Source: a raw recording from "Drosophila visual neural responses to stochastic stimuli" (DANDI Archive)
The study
The authors manipulate single neuron types in the fly motion-detection circuit, mainly through ion channel expression, and ask how the timing of excitatory and inhibitory inputs relates to the speed tuning of the direction-selective cells T4 (light edges) and T5 (dark edges).

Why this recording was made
It is one of many, across genotypes and controls. In this living female fly, the amacrine cell CT1, an inhibitory input to T4, is blocked with tetanus toxin. T4 and T5 express GCaMP6f, which brightens as calcium rises; two-photon imaging of the optic lobe, 930 nm excitation. Left: fluorescence. Right: change from each pixel's 25th percentile in this clip (dF/F, -32.6% black to +300.7% white). The clip covers 0 to 59.69 s, the first 780 of 12762 raw frames, 4 averaged per frame (about 0.31 s), assuming 13 Hz (the series header says 3 Hz, taken as an error). Visual stimuli were used, but what was shown and when is not stored. Scale and orientation are unknown. Stored frames appear already motion-corrected, which can leave black margins and jumps; stripes or uniform flicker are probably stray stimulus light. Bleaching is uncorrected. Nobody chose this clip for its content; it may be uneventful.

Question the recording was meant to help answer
How do T4 and T5 respond to visual stimuli when CT1 output is blocked?

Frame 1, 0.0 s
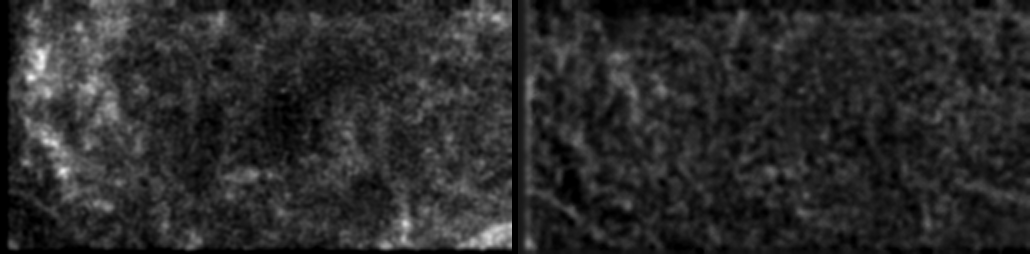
T4 and T5 are the fly's first strongly direction-selective neurons. In other work, T4 dendrites in the medulla combine excitation from Mi1 and Tm3 with spatially offset inhibition from Mi4, C3 and CT1, while T5 dendrites in the lobula perform a similar computation on dark-edge inputs and also contact CT1. Their axons sort by preferred direction into the four layers of the lobula plate. CT1 is a single wide-field GABAergic cell per optic lobe whose terminals act almost independently, column by column. Here tetanus toxin should cleave its synaptobrevin and stop vesicle release, so the experiment asks whether T4 and T5 still respond selectively, and at which speeds, without that delayed inhibition.

At this moment the T4/T5 population appears close to rest. GCaMP6f is brightest in a patchy band of neuropil along one side and in one corner, with dimmer processes between, but this reflects indicator expression and density of neurites as well as resting calcium. The dF/F map is low and grainy, with no column or layer standing out; the faint thin lines beside tissue edges could be slight displacement rather than calcium. I cannot assign these regions to medulla, lobula or lobula plate, and one frame cannot reveal whether losing CT1 raises baseline activity.

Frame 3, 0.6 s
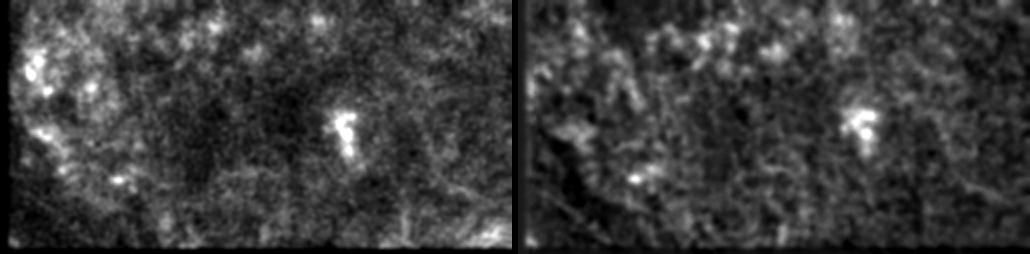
Many T4/T5 neurites have just become active at once: calcium jumps in one compact, branched cluster, and a row of smaller sites in the neuropil on the same side as the dark zone's far edge and in the outer band rises with it. The cluster is only slightly raised at 0.3 s and nears the top of the dF/F scale by 0.6 s, so most of the rise takes about one averaged frame, as expected for GCaMP6f following rapid calcium entry, probably through voltage-gated channels opened by synaptic depolarisation.

The other sites roughly double their signal, and about an eighth of the neuropil is raised by more than 90%, while the darkest neuropil gains little. A uniform light artefact alone therefore does not explain the pattern, though a tissue shift at this step could contribute to the weaker patches. Such wide but patchy recruitment would suit a stimulus reaching many retinotopic columns, with the strongest drive in a few; coordinated spontaneous activity is also possible. The cluster could be the dendrites or axon terminals of one or several cells. T4/T5 calcium can thus still rise strongly with CT1 output blocked; direction and speed selectivity remain untested.

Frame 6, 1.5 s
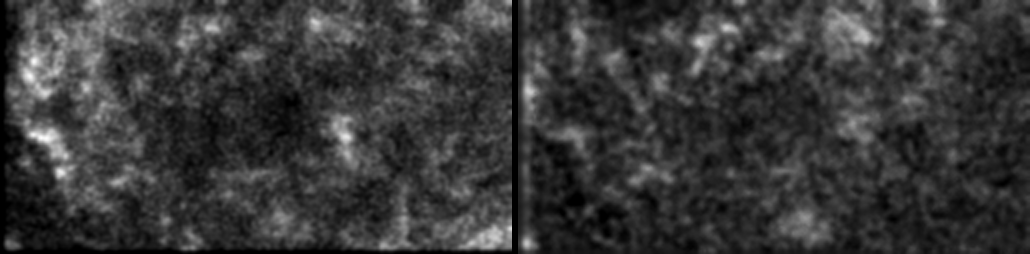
The first active T4/T5 neurites are on their way back toward rest while a separate group takes its turn. Calcium in the branched cluster has dropped by about a third at 0.9 s, but is still near 100% above its low values at 1.5 s. Its signal halves in roughly 0.6 s, about twice as slowly as GCaMP6f is known to let go of calcium, so either calcium itself lingers or some excitation continues while pumps and exchangers clear it. The depolarisation is therefore waning without CT1 release; fading excitation or remaining inhibition, for example from Mi4 and C3, could explain that.

A second patch, some distance away, is near rest at 0.9 s, bright at 1.2 s and at half that height by 1.5 s. With the sites opposite still at about twice rest, this makes 1.2 s as widely active a moment as 0.6 s. Such staggered, local pulses suit a stimulus reaching different retinotopic columns in turn, but two sites cannot establish a direction, and spontaneous activity remains possible. Several sites in the outer band stay raised until 1.2 s, then dim; the softer detail at 1.5 s means slight movement may contribute to that drop.

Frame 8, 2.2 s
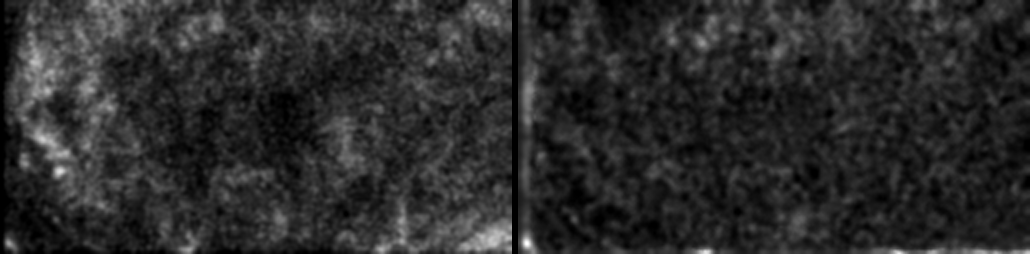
The T4/T5 population has now settled almost to rest, with no new group clearly taking over. The first branched cluster and the second patch both fade steadily through 1.8 s and are nearly lost in the grain by 2.2 s, while only a few weak sites in the outer band stay slightly raised. A decline over about 0.7 s with no new peak is what pumps and exchangers would produce once calcium entry has stopped, with GCaMP6f unbinding adding some lag.

Sites far apart decline together, so probably a shared drive, such as a brief stimulus, has ended. A small focal shift or a drop in stray light could add to this, although the cluster remains faintly visible at its old place. Blocking CT1 therefore does not leave these neurites locked in prolonged activity. Because dF/F is scaled to this clip's own low values, it cannot show whether resting calcium is higher than in flies with working CT1.

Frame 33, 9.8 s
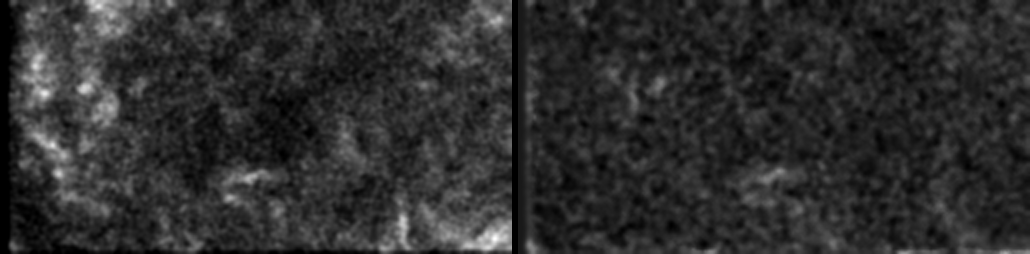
The T4/T5 population stays mostly quiet for several seconds, then small groups of neurites become active briefly, from about 7.7 s onward. The dF/F map is nearly featureless around 4.6 to 6.2 s. A compact spot beside the dark zone then doubles its signal at 7.7 s and is lost by 8.3 s, when a small site on the side away from the bright band rises, fading by 9.2 s. Two bouton-like spots at the inner side of the outer band join from 8.9 to 9.5 s, while a thin, elongated process in the dimmer neuropil wavers up at 8.9 s, down at 9.5 s and up to about twice rest at 9.8 s. All stay well below the top of the scale, so they probably reflect weaker or fewer depolarisations than the first burst.

These sites brighten in the raw fluorescence while many neighbours do not, which favours real calcium entry, but the elongated process is faintly visible at rest, so its wavering could also be focus. Paired bright and dark edges beside the band at 3.4 s show that displacement can mimic activity. Such sparse events could be spontaneous or driven by weak local motion. The quiet spell shows that losing CT1 output does not by itself cause continuous, widespread calcium activity here.

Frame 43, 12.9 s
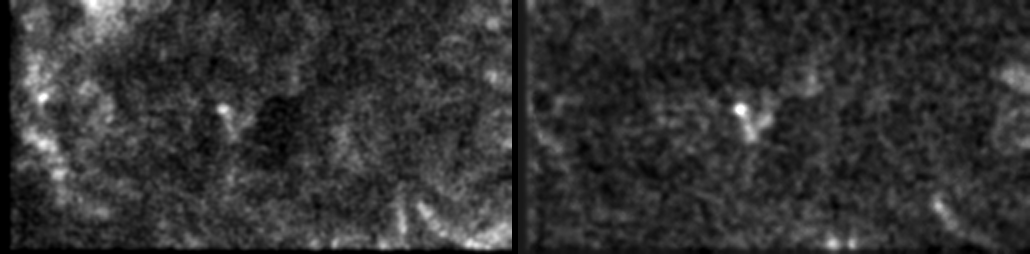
T4/T5 neurites are becoming active again, in local pulses that move among sites. The elongated process from 9.8 s is back near rest by 10.5 s, while a curved neurite beside the bright corner neuropil more than doubles its signal by 10.2 to 10.5 s and then stays raised through 12.9 s. Its dip at 11.4 s coincides with a sideways tissue shift, so this is more likely one long elevation than two separate inputs, although displacement at a bright edge could contribute to the rise itself.

A diffuse patch brightens at 12.3 s and fades over the next two averaged frames, as a nearby forked neurite, near rest at 12.3 s, jumps close to the top of the scale at 12.6 s and holds there at 12.9 s. The patch and fork overlap in time, as if activity passes between neighbouring neurites. The fork also brightens in raw fluorescence, so rapid calcium entry is likely. It lies at the place where a compact spot flashed at 7.7 s, which suggests a locus that is readily recruited. Calcium signal is strongest in a compact swelling at one tip, perhaps a synaptic bouton with dense calcium channels or simply the part best in focus. Without CT1 output, strong activity can remain confined to single neurites.

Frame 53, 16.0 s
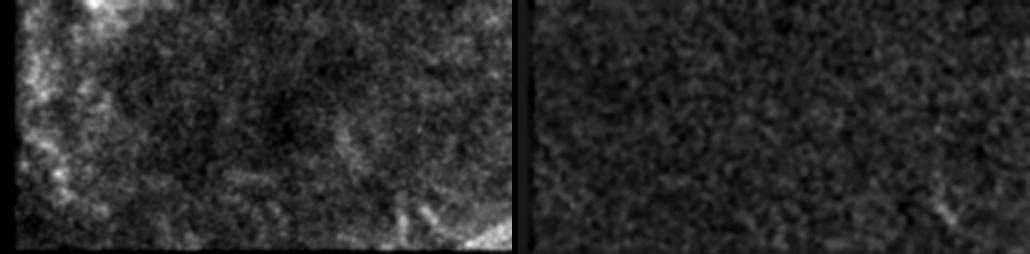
The T4/T5 neurites that were active at 12.9 s return to rest, and no strong new group replaces them. Calcium in the forked neurite drops most in a single step by 13.2 s, lingers at about twice rest until 13.8 s, mainly in its tip swelling and branch point, and is lost in the grain by about 14.8 s. Pumps and exchangers clearing calcium, with GCaMP6f unbinding slowly, would give such a decline; the plateau may mean weak continuing input, and the lingering spots may be where more calcium entered, or just where focus is best.

Sites at the field edges fade over a similar period, so a shared drive may have ended, though edge signals are vulnerable to tissue shift. The elongated process that rose at 9.8 s reappears at 15.1 to 15.4 s with a dF/F rise of about 50 to 65%, then drops to rest within one averaged frame. A brief second input is possible, but so sharp a loss, in a process that is also faintly visible at rest, fits a passing change of focus as well. The curved neurite beside the corner neuropil remains raised at 16.0 s, through continuing input or displacement. Strong local activity again ends within about 2 s without CT1 output.

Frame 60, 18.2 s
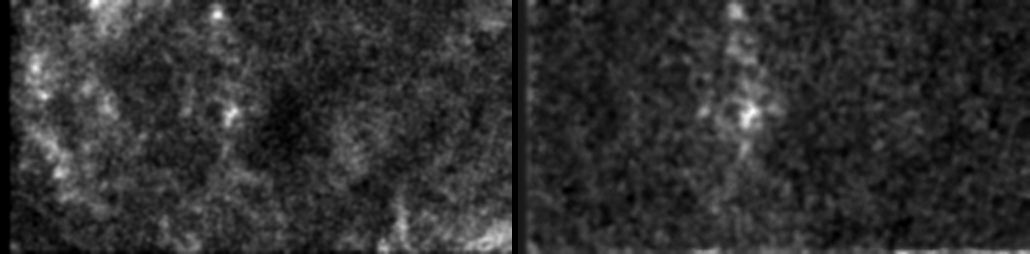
After about 1.5 s of near-rest, T4/T5 neurites become active together along a narrow strip through the dimmer neuropil. The strip is silent at 17.5 s, weakly raised along much of its length at 17.8 s, and much brighter by 18.2 s, with a compact core and smaller spots in line with it. Calcium is therefore still building over two averaged frames, probably because depolarisation continues or further cells join in.

The aligned spots could be boutons of one axon, or terminals of several neighbouring cells sharing input. A strip would suit a retinotopic column or a direction layer, but the anatomy here cannot decide. Because most of the strip rises together, no direction of spread is resolved. Raw fluorescence brightens too, without paired dark edges, so calcium entry is likelier than displacement, although the margin does shift at 18.2 s.

The curved neurite beside the corner neuropil fades by about 17 s. With CT1 output blocked, activity still stays spatially restricted, whether driven by a stimulus or spontaneous.

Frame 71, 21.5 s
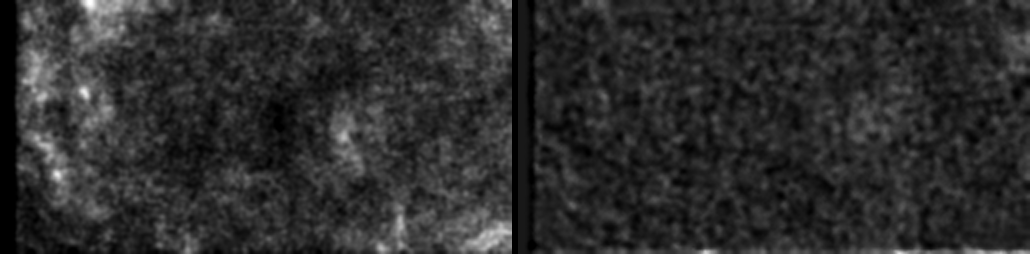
The T4/T5 activity along the strip climbs to its peak at 18.5 s, then collapses. At 18.5 s the compact core reaches the top of the dF/F scale, the strip brightens along more of its length and the spot at its end roughly triples, so excitation has kept calcium building for about 0.6 s. The core coincides with the fork that was active at 12.6 to 12.9 s, so the same few neurites are probably being recruited again, now with aligned neighbours. By 18.8 s the core has given way to a broader, dimmer patch with a separate spot beside it, as if neighbouring terminals are still active while the first decline; a small tissue shift could also redistribute the signal.

Little is left at 19.1 s, and the strip is back in the grain by 19.4 s. Calcium entry has therefore stopped and pumps cleared the calcium quickly, without CT1 release; the last step is about as fast as GCaMP6f can report, so movement out of focus may have sharpened it. The spot at the strip's end alone doubles again at 20.3 to 20.6 s and is fading by 20.9 s, consistent with a brief residual input or wavering focus.

At 21.5 s the neurites of the first branched cluster, beyond the dark zone, brighten weakly, about 50% above rest. The tissue margin shifts too, so I would not yet call it a response.

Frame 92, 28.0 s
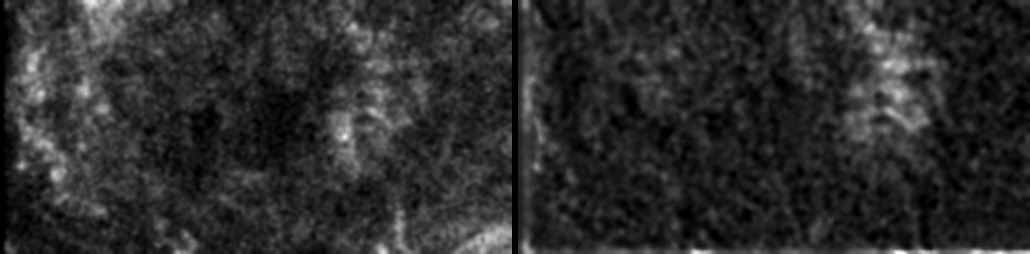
The T4/T5 population rests for about 5 s, then a whole neighbourhood of neurites becomes active together. The hazy rise at 21.5 s is gone by 22.8 s and leads to nothing, so it was either a very weak input or wavering focus. Only faint sites near the field edges rise until 24.6 s, and the population is near rest at 25.8 and 27.1 s.

By 28.0 s, calcium is raised in several clumps and a sharply bent thin neurite beyond the dark zone, a wider group than the single fork or strip seen earlier. Such joint recruitment probably means several neighbouring cells share excitatory input, as when motion crosses adjoining retinotopic columns, though one branching arbor or spontaneous activity could look similar.

The tissue has been shifting, and these fine branches also appear newly in raw fluorescence, so movement into focus may contribute. With CT1 blocked, the neurites still alternate between near-silence and strong local activity.

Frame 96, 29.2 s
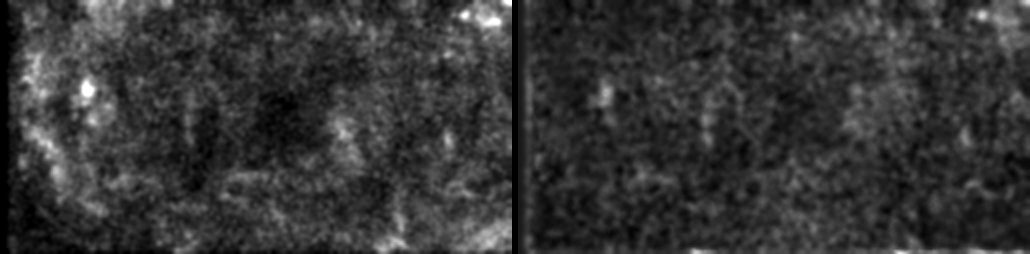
The T4/T5 response widens to a second territory, then largely disappears as smaller sites elsewhere take over. As the group beyond the dark zone strengthens at 28.3 s, a broad, hazy patch of neuropil on the opposite side, barely raised at 28.0 s, joins it, peaks at 28.6 s and is already falling at 28.9 s. Near-simultaneous activity at separated sites probably means shared drive, perhaps wide-field motion or light change, reaching many fine neurites.

Within the first group, the calcium peak moves from a compact spot at 28.3 s to two bouton-like swellings and a thin process at its far end by 28.9 s. This could be successive cells being recruited. However, the bent neurite blurs at 28.3 s and reappears at 28.6 s, so changing focus could also shift the peak.

By 29.2 s the swellings have lost more than two-thirds of their signal in one averaged frame, while the rest of the group falls by about half, a pace that calcium clearance and GCaMP6f unbinding can produce. A real decline is therefore likely, sharpened at the swellings by the tissue shift at this step. At the same moment a group of spots appears in a corner of the field away from the outer band, with a bouton-like spot beside that band, so activity moves to new sites as well as ending. The shift still prevents exact timing of recovery without CT1.

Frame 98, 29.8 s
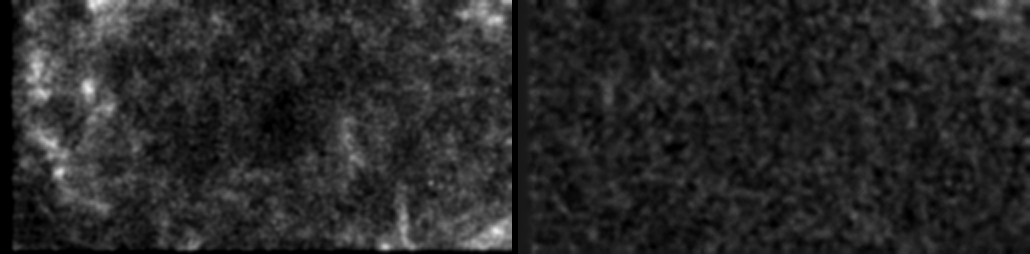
The T4/T5 population returns almost to rest, but not all sites quieten together. The fine processes and the hazy patch that were raised across the field at 29.2 s are mostly gone by 29.5 s. The bouton-like spot beside the outer band fades from about 140% above rest at 29.2 s to 50% by 29.8 s, in raw fluorescence as well. The group of spots at the field corner away from that band, distinct from the brightly labelled corner neuropil, instead strengthens to its peak at 29.5 s before halving by 29.8 s. The labelled corner itself stays steady, which argues against a general change in light.

The gradual falls at these two sites suit calcium being pumped out and GCaMP6f unbinding after a brief input. The faster loss of the fine processes, as the tissue margin shifts, probably includes a change of focus. At 29.8 s the elongated neurite beyond the dark zone is clear in raw fluorescence with almost no dF/F rise, so it is probably visible through resting indicator fluorescence.

This episode, with its separated groups, thus ends within about 2 s without CT1 output, so other inhibition or loss of excitation must suffice, though movement still obscures its exact time course.

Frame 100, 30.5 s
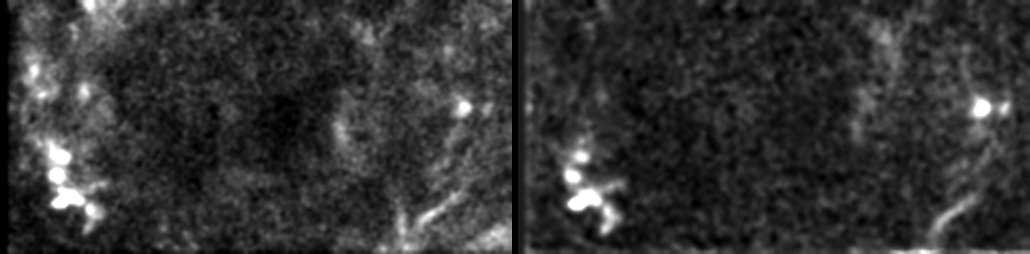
T4/T5 neurites fire up again after less than half a second near rest, at sites on both sides of the dark zone. In the outer band, a branched process and an adjacent bouton-like swelling jump in calcium by 30.2 s; by 30.5 s they are at the top of the dF/F scale, roughly fourfold above their low values, and a second swelling and another branch have joined. Such a steep, continuing build-up suggests voltage-gated calcium entry under sustained depolarisation, with GCaMP6f accumulating the signal.

Beyond the dark zone, a compact spot and a curved neurite beside the corner neuropil start rising at 30.2 s too, and hazier neuropil follows by 30.5 s. The shared onset favours common drive, perhaps wide-field motion or a light change, over independent spontaneous events. The margin shifts slightly, but a neighbouring thin process does not brighten, so focus alone is unlikely. Without CT1 output, strong excitation still reaches selected neurites while much of the neuropil stays quiet.

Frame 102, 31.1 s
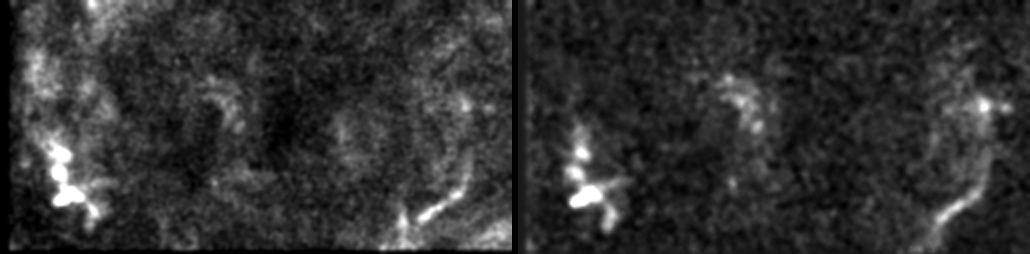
T4/T5 activity is now passing between groups rather than ending everywhere at once. Beyond the dark zone, the compact spot has begun to decline, losing about a quarter of its signal by 31.1 s while remaining nearly threefold above rest, and the hazy neuropil that rose with it is nearly at rest. An arc of neurites on the opposite side of that zone, barely raised at 30.5 s, rises as haze at 30.8 s and resolves into several bouton-like spots by 31.1 s. The arc lies along the strip that was active at 18.2 to 18.8 s, so this locus is being recruited again. This could be motion or a light edge reaching new retinotopic columns, though one such handover cannot give a direction. The arc brightens in raw fluorescence too, so calcium entry is likely, with returning focus probably sharpening it.

The branched process in the outer band stays near the top of the scale, probably through continued or repeated depolarisation, since entry must keep pace with pumping. Its upper swellings dip at 30.8 s and partly recover, which fits wavering focus. The curved neurite strengthens along more of its length, so its excitation probably continues. Without CT1 output, sites thus still switch off on separate schedules.

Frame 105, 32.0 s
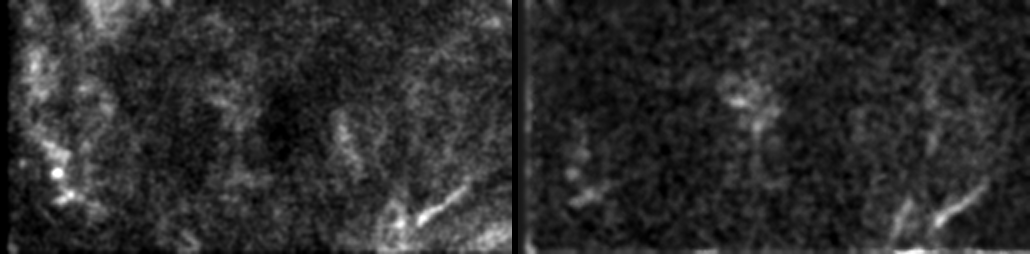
The T4/T5 sites are now switching off in turn. In the outer band, the branched process stays strong until 31.4 s, then dims over the next 0.6 s to slightly above rest. Its shape stays recognisable as it fades, so pumps clearing calcium after entry stops explain this better than loss of focus. Its lower side branch fades before the thick swelling, perhaps because a thin neurite has more membrane, and so more pumping, per volume, or because the swelling started with a larger signal.

The arc of neurites peaks later, at 31.4 s, with weaker activity running along a tail, and is still raised at 32.0 s. This supports the earlier handover, but still gives no direction.

The curved neurite loses its far end and nearby spot by 31.7 s, while its segment beside the corner neuropil stays raised. A process next to it appears at 32.0 s, but the tissue margin shifts too, so movement may contribute. Strong activity thus again ends without CT1 output.

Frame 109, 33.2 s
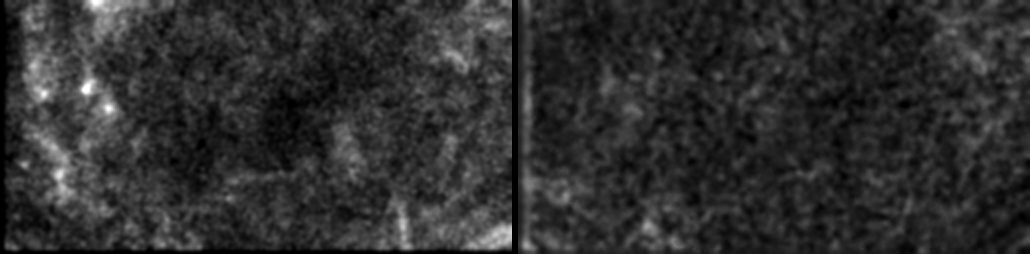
The T4/T5 population returns almost to rest, mostly by gradual declines. The arc of neurites loses calcium to become haze at 32.3 s and a few weak spots by 32.6 s, while the last signal in the outer band fades in parallel. That pace suits pumps clearing calcium as GCaMP6f unbinds after excitation has waned.

Beside the corner neuropil, the neighbouring process strengthens briefly at 32.3 s while the curved neurite is already falling. Both then decline by roughly a third per averaged frame through 33.2 s, with no sudden step. Their endings therefore look like calcium clearance too, the neighbour lagging by about one frame as if its input stopped later.

By 33.2 s, two bouton-like spots in the outer band have risen together to about 70% above rest. Because these swellings are bright at rest, this modest dF/F is a large gain in raw fluorescence. They are probably active again, at or near sites seen at 8.9 to 9.5 s, though movement into focus remains possible. A faint patch of neuropil at the far field edge is starting to rise as well. A thin process in the dim neuropil shows no clear dF/F rise and is more likely resting indicator. Without CT1 output, sites thus recover within about a second while others start anew.

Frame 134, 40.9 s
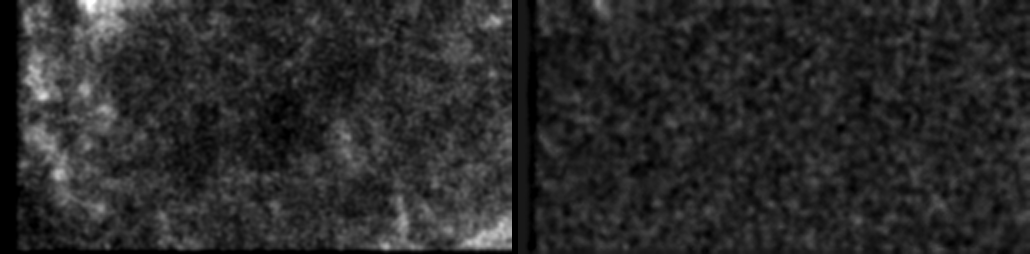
The T4/T5 population fires a short run of local pulses at separate places, then rests. At 33.5 s a compact patch of neuropil at the far field edge, away from the outer band, rises to more than 150% above rest and halves within 0.3 s. At 34.2 s a branching neurite on another side of the field doubles its signal for one averaged frame. By 34.8 s a spot at the field edge peaks near the level of the strongest local events, and it is mostly gone by 35.4 s. Three sites active in turn within about 1.3 s could be a stimulus crossing separate columns, but their order alone gives no direction, and spontaneous activity would look similar. The two bouton-like spots of the outer band stay raised until 34.2 s and return to rest by 34.8 s, together, as one input or one change of focus would make them.

A short curved neurite near the corner neuropil is raised from 34.8 to 36 s beside a dark edge. Similar bright-dark pairs trace the outer band at 35.4 to 35.7 s and 38.5 to 39.7 s, so tissue movement probably explains much of those signals.

After that only weak, diffuse rises appear, and by 40.9 s dF/F is nearly featureless. Without CT1 output, these neurites can still return to a low calcium state, probably because excitatory drive is weak.

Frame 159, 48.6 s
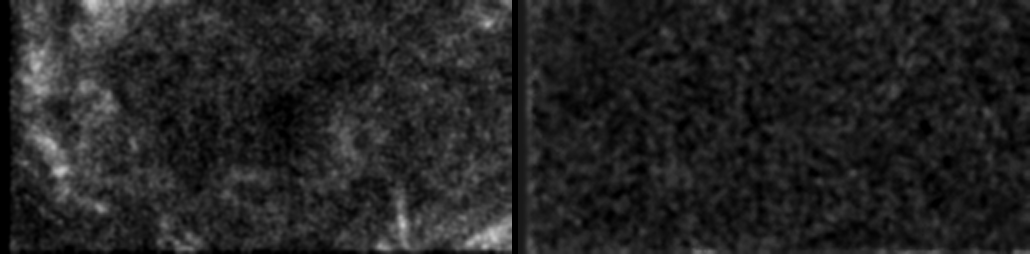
The T4/T5 population is quiet apart from two brief local episodes. At 43.7 to 44.0 s calcium doubles along the strip beside the dark zone that was active at 17.8 to 18.8 s, again with a compact core and a separate spot at its end. A small site on the far side of the field rises with it and is still high at 44.3 s, when the strip has nearly faded. The same arrangement of sites recurring about 25 s later argues for a fixed set of neurites with common input, and brightening in raw fluorescence favours calcium entry. Bright-dark pairs along the outer band at 43.4 s show that displacement contributes there.

A second episode runs in order. A patch of neuropil near the field edge rises at 45.5 s and peaks at 45.8 s. A thin neurite ending in a hooked branch and compact swelling, next to the strip, then peaks at 46.2 s as the patch declines, and it fades through 46.8 s to rest by 47.4 s. This handover of about 0.3 to 0.4 s could be an edge moving from one group of columns to another, or two independent events; it does not give a motion direction.

The short neurite beside the corner neuropil stays visible without a dF/F rise, consistent with resting indicator. Without CT1 output, sparse activity thus still recurs at the same sites and returns quickly to quiet.

